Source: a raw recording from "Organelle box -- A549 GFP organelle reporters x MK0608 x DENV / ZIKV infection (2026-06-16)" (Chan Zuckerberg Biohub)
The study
Live A549 human lung adenocarcinoma cells carry one GFP organelle marker and one mCherry virus reporter. Wells are uninfected or infected with dengue or Zika virus, and receive MK-0608, an inhibitor of viral genome replication, or its solvent DMSO.

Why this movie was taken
It is one of 9 fields of well B3, uninfected with 30 µM MK-0608, a no-virus comparison for the infected and DMSO wells. Top left: GFP-G3BP1, a marker for stress granules. Top right: label-free phase, one plane. Bottom left: mCherry pAL40, a dengue infection sensor; from general knowledge, not the record, such sensors are anchored in the endoplasmic reticulum and move into the nucleus when cut by viral protease. Bottom right: merge, GFP green, mCherry magenta. Spinning-disk confocal, 0.353 µm per pixel, four frames at 0, 6, 12 and 18 h after the first. GFP is a maximum projection that may miss part of the cells' depth. Fluorescence is reduced in size, gamma 0.7, fixed contrast, and bright parts can saturate. Bleaching, drift and focus are uncorrected; cells can move, divide or detach unseen between frames. Fields may overlap.

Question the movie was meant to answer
Without virus but with MK-0608, how are G3BP1 and the sensor distributed, and does either, or the cells, change over 18 h?

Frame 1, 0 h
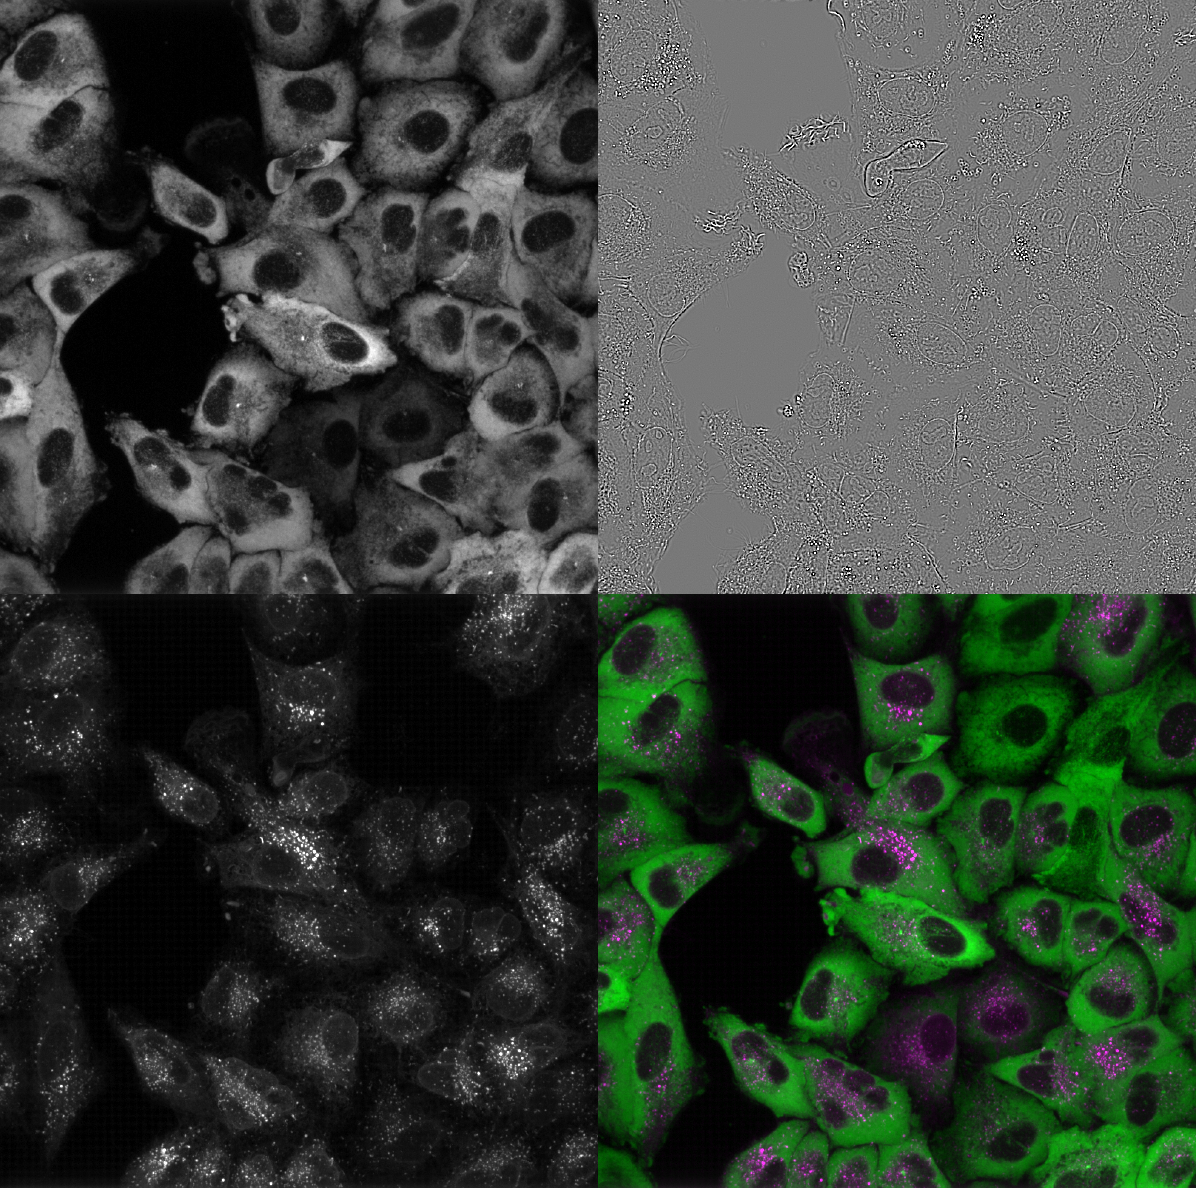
G3BP1 is an RNA-binding protein that normally stays dispersed in the cytosol. When translation initiation stalls and mRNAs leave polysomes, it binds the exposed RNA and condenses into stress granules (PMC10824102). The sensor should sit on the ER membrane, with its mCherry part released to the nucleus only if dengue protease cuts it, as in a related published reporter (PMC9640912). MK-0608 is an adenosine analogue whose triphosphate, from other work, inhibits viral RNA polymerases (PMC4862633). With no virus here, the field tests whether drug, culture or imaging alone disturbs either reporter.

At this point the cells look largely unstressed. G3BP1 fills the cytoplasm smoothly and is excluded from nuclei, and the few small bright specks near some nuclei are too sparse to suggest a general stress-granule response. Its level varies between neighbours, with two adjacent cells very dim, probably reflecting uneven transgene expression.

The sensor shows no sign of cleavage, but nuclei are not empty: most carry a faint haze, usually weaker than the cytoplasm around them yet clearly above the nuclei of sensor-free cells. ER lying over the nucleus or a little free mCherry could cause it. Beyond a faint cytoplasmic and nuclear-rim signal consistent with ER, the sensor gathers in perinuclear puncta, perhaps lysosomes, where acid-resistant mCherry can persist; no marker here tests that. Several cells on the upper right carry G3BP1 but almost no sensor, so they could not report cleavage. The cells form a spread epithelial sheet around an open gap, and several have lobed or multiple nuclei.

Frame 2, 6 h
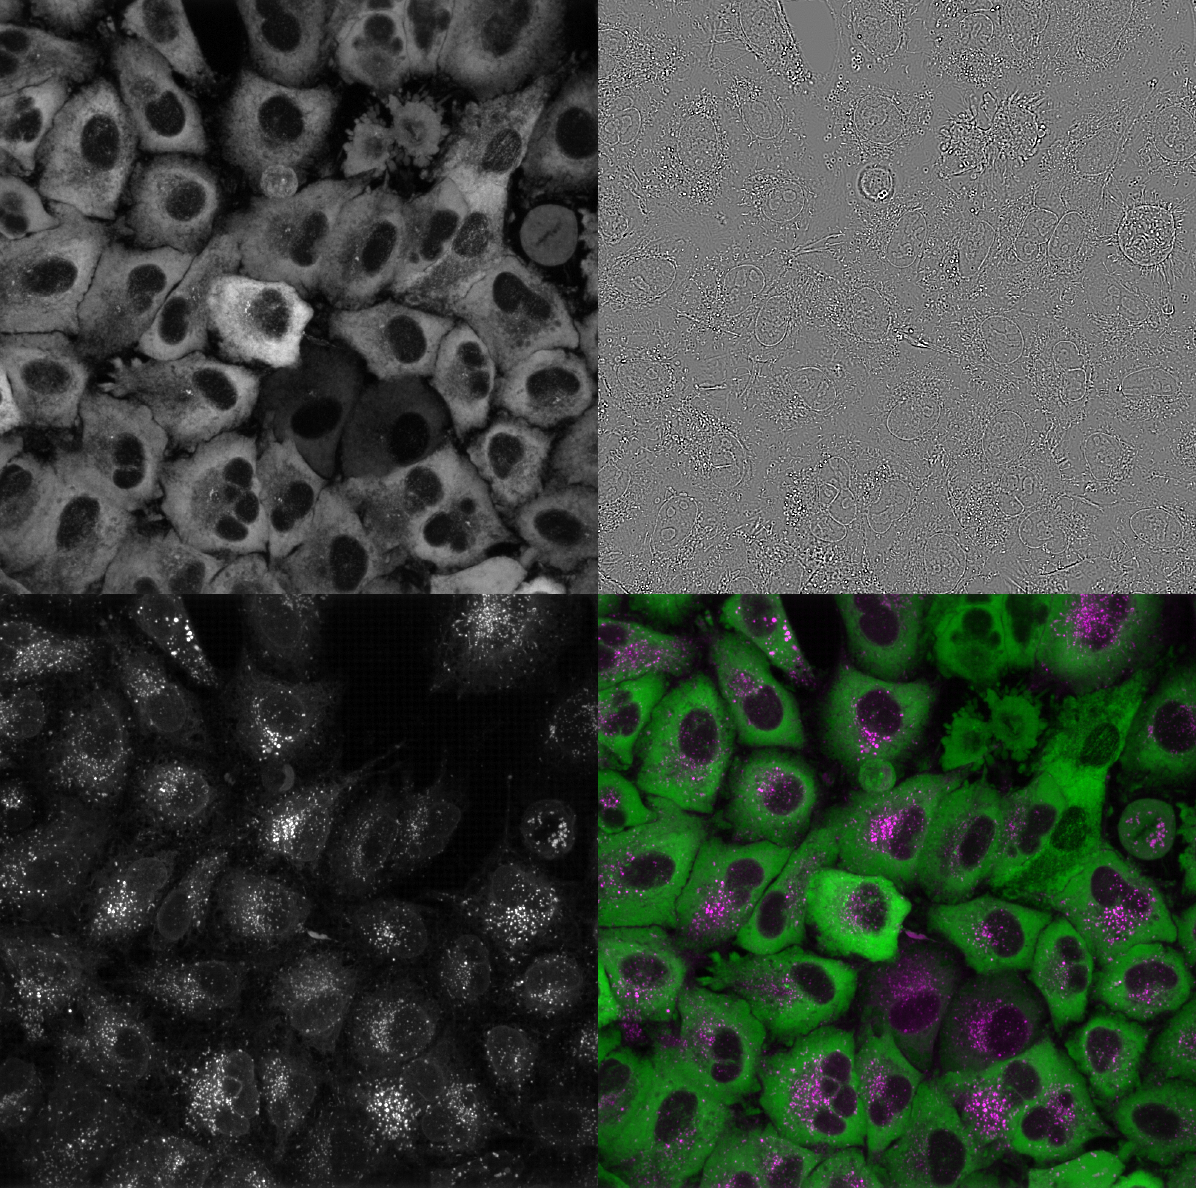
The epithelial sheet has nearly closed its gap: cell-free space falls from about a quarter to a tenth of the field, probably as cells crawl and spread from the edges. Division may have added cells, but six-hour steps hide their paths. The pair of G3BP1-dim cells still sits side by side, so the sheet rearranged without fully scrambling its neighbours.

Some cells are cycling despite MK-0608. One on the right has rounded up to about 21 µm, with G3BP1 throughout and no dark nucleus, as expected once the nuclear envelope breaks down. A thin bar that excludes G3BP1 crosses its middle, most likely the metaphase plate, and the sensor puncta lie outside that zone. Two small, ragged-edged cells nearby look like daughters respreading. They lack sensor, as did the cell there earlier, which is probably their parent. A small round body, near where a shrunken bright cell sat at 0 h, is more likely a dying cell.

G3BP1 remains diffuse with only scattered specks, giving no sign of a general stress-granule response. The sensor still forms perinuclear puncta and nuclei keep only the faint haze seen at 0 h, so no cleavage is evident.

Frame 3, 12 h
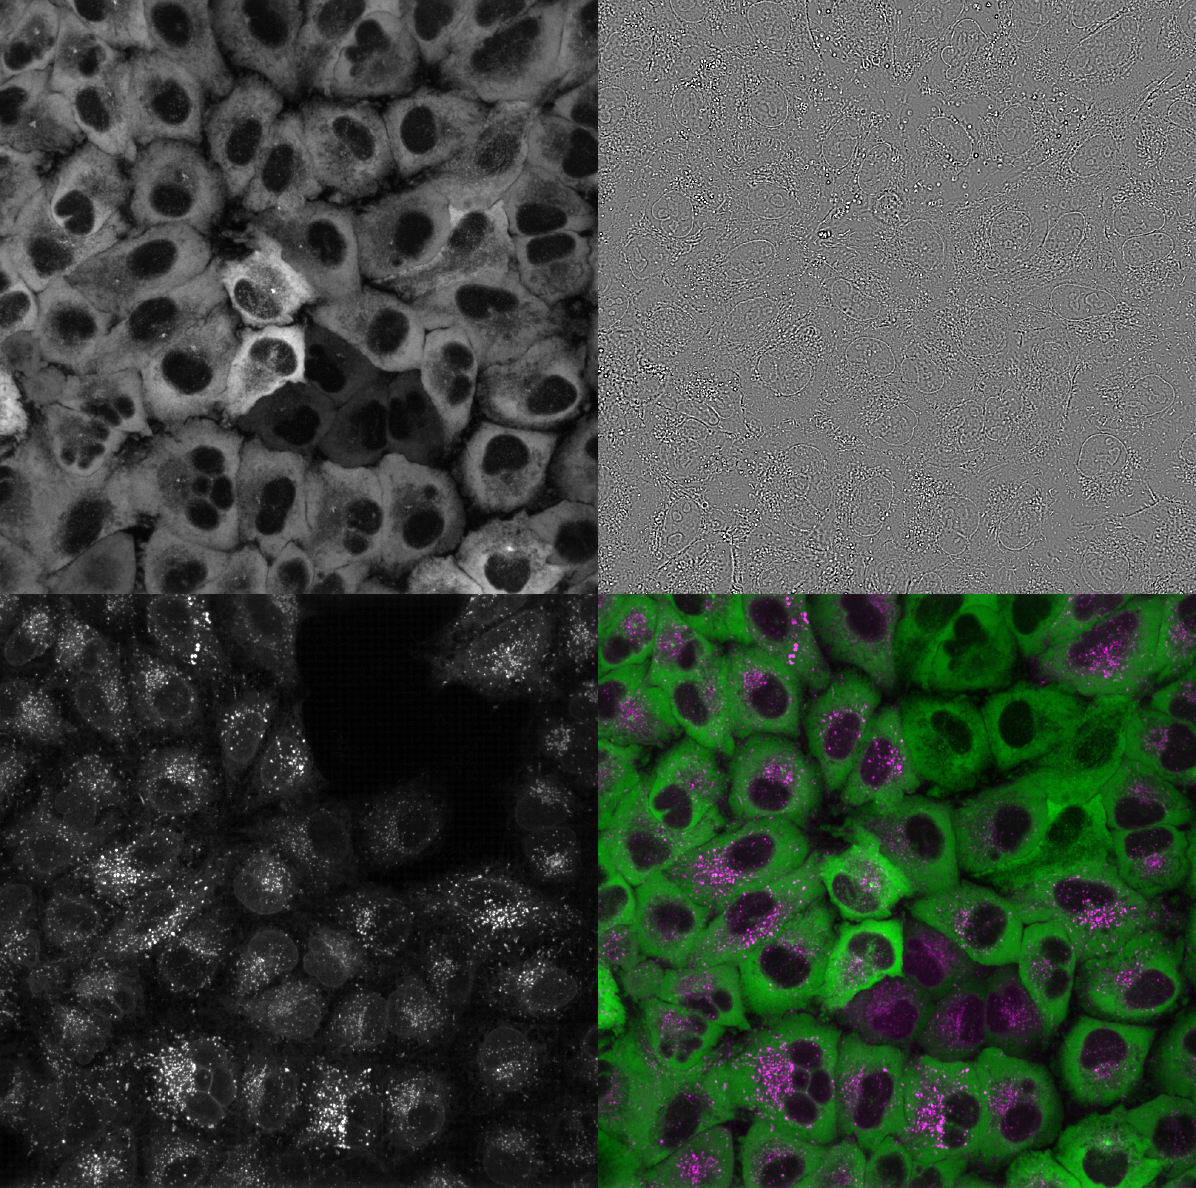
The cells are dividing despite MK-0608, and inherited reporter levels now make the lineages readable. The two G3BP1-dim cells have become four dim neighbours, and the single brightest cell has been replaced by two similarly bright ones. Both daughters keep roughly their parent's level, supporting stable differences in transgene expression. The rounded cell on the right has apparently given rise to the paired cells now there, supporting the mitosis reading. The ragged, sensor-free pair has flattened into two smooth epithelial cells, as expected of respreading daughters. Left of them, two cells with large sensor puncta probably descend from one similarly loaded cell, so puncta seem to be shared between daughters. At the left edge, two small rounded cells pressed together, with pale, barely excluded nuclei, are probably a newly divided pair. Division and spreading have filled most of the remaining spaces.

G3BP1 stays diffuse, with only isolated specks, so proliferation and crowding have not triggered a general stress-granule response. The sensor remains mainly perinuclear. The G3BP1-dim cells' nuclei carry more sensor haze than their neighbours', in the sensor signal itself and not just because G3BP1 is weak. They already did at 0 h, and these cells keep their cytoplasmic puncta. This looks like a stable trait of the lineage, perhaps higher sensor expression, and is not convincing cleavage.

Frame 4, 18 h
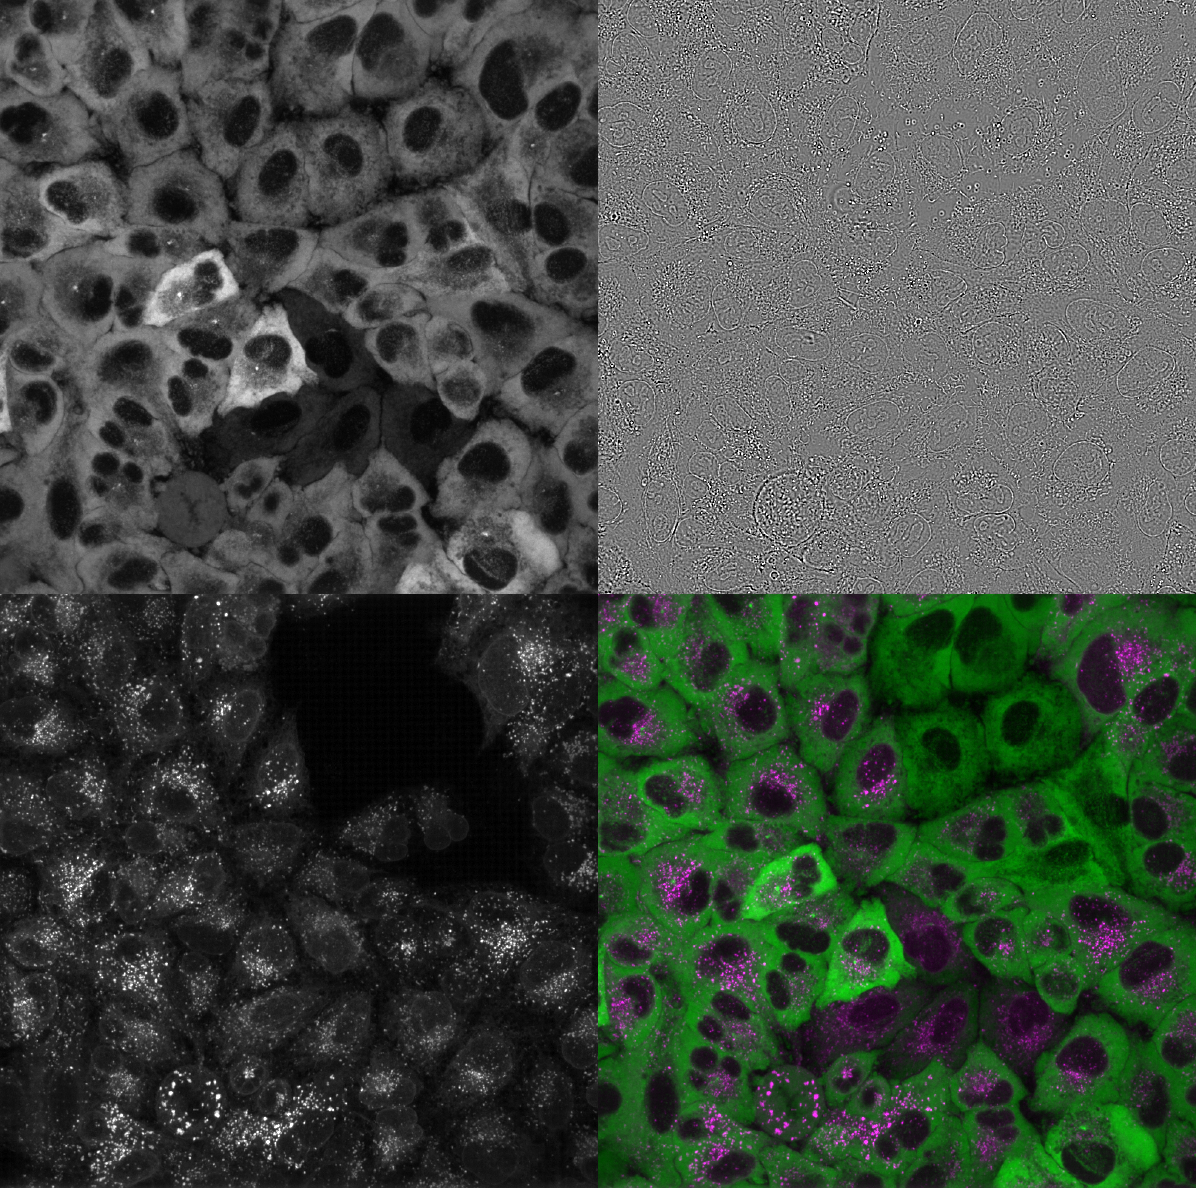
Cells are still entering mitosis at 18 h of imaging, though not always normally. A large rounded cell, about 27 µm across, has lost its nuclear boundary, and G3BP1 fills it evenly except for a faint three-armed figure, probably chromosomes on a tripolar spindle. Its big sensor puncta ring the periphery, as expected if the spindle excludes vesicles, and would allow both puncta and chromosomes to be shared unevenly. It probably came from the puncta-rich cell with about four nuclei seen there at 6 and 12 h; such cells often carry extra centrosomes. Multinucleate cells are also present in uninfected DMSO wells, so they do not need MK-0608, and one odd spindle cannot be blamed on it.

Small cells beside it, and others to the right of the dim group, look like recent daughters. The dim cells remain four, while the two brightest have moved apart.

Crowding and mitosis have still not triggered widespread G3BP1 condensation, only isolated specks. Sensor puncta stay perinuclear in interphase cells and the sensor-free patch persists. The sensor's level per cell area has risen by about half since 0 h, but it rises as much in uninfected DMSO fields, so crowding or continued expression is likelier than the drug. Neither reporter shows a general redistribution over 18 h.

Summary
G3BP1 waits in the cytosol and condenses with mRNA when translation initiation stalls; the sensor should remain in ER membrane until viral protease cuts it. Without virus, neither switch visibly tripped while the epithelial cells spread and proliferated. At 0 h the sheet bordered an open gap, G3BP1 was diffuse and the sensor sat mostly in perinuclear puncta, with only a faint haze over nuclei. By 6 h cell-free space had fallen from about a quarter to a tenth of the field, one cell had rounded in probable metaphase and a ragged pair was probably respreading after division. By 12 h the two G3BP1-dim cells had become four and the brightest cell two, so expression level passed to daughters. At 18 h the sheet was crowded and a large mitotic cell, probably from a multinucleate parent, appeared to have a tripolar spindle. G3BP1 condensed only into isolated specks throughout, and a sensor-free patch persisted. Six-hour steps leave parentage and most cell paths inferred.

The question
The movie largely answers this. All four frames show diffuse cytoplasmic G3BP1 with sparse specks, and sensor in perinuclear puncta with a faint reticular or rim signal and no convincing nuclear entry. Neither distribution shifted generally. Sensor level per cell area rose by about half, but two uninfected DMSO fields rose at least as much. A dengue DMSO field shows that both reporters can respond: sensor fills most nuclei by 12 h, and some cells hold bright G3BP1 granules at 12 h and many more condense it by 18 h. The cells here did change: they nearly closed the gap (0 to 6 h) and divided (6, 12 and 18 h), so 30 µM MK-0608 did not block proliferation. DMSO fields also filled their gaps and divided, but too few fields and frames were compared to exclude slower growth or altered mitosis, and 0 h may not precede drug addition. Sensor-free cells could not report cleavage, and brief granules could fall between frames.

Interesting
1. Lobed or multiple nuclei are present from 0 h, and a three-armed mitotic figure appears at 18 h where a multinucleate cell had been. Failed cytokinesis may leave extra centrosomes; in other cell lines tetraploid cells often build multipolar spindles (PMC3208627). The nuclei are clear, and DMSO fields have them too; the spindle is probable, its cause unknown. Stain DNA, tubulin and centrosomes, and image every few minutes with DMSO, drug and unmodified A549 cells.

2. Much of the sensor lies in puncta, and these surround the mitotic figure at 18 h. ER turnover may deliver it to lysosomes, where mCherry is not quenched as GFP is (PMC6961211), leaving less sensor available to protease. In the dengue field the puncta persist while the diffuse cytoplasmic signal falls and nuclei fill, which fits a store that protease cannot reach. The puncta are certain; their identity is a guess. Test with LAMP1 or LysoTracker, bafilomycin, and an ER marker.

3. Sensor-free cells and G3BP1-dim cells stay grouped and keep their levels, and the dim cells' nuclei carry extra sensor haze from 0 h. Clonal transgene silencing or loss could explain the missing reporters. Inheritance in the dim group is likely; the mechanism is open. Sort these cells, measure transgene copies and test re-expression with chromatin inhibitors.

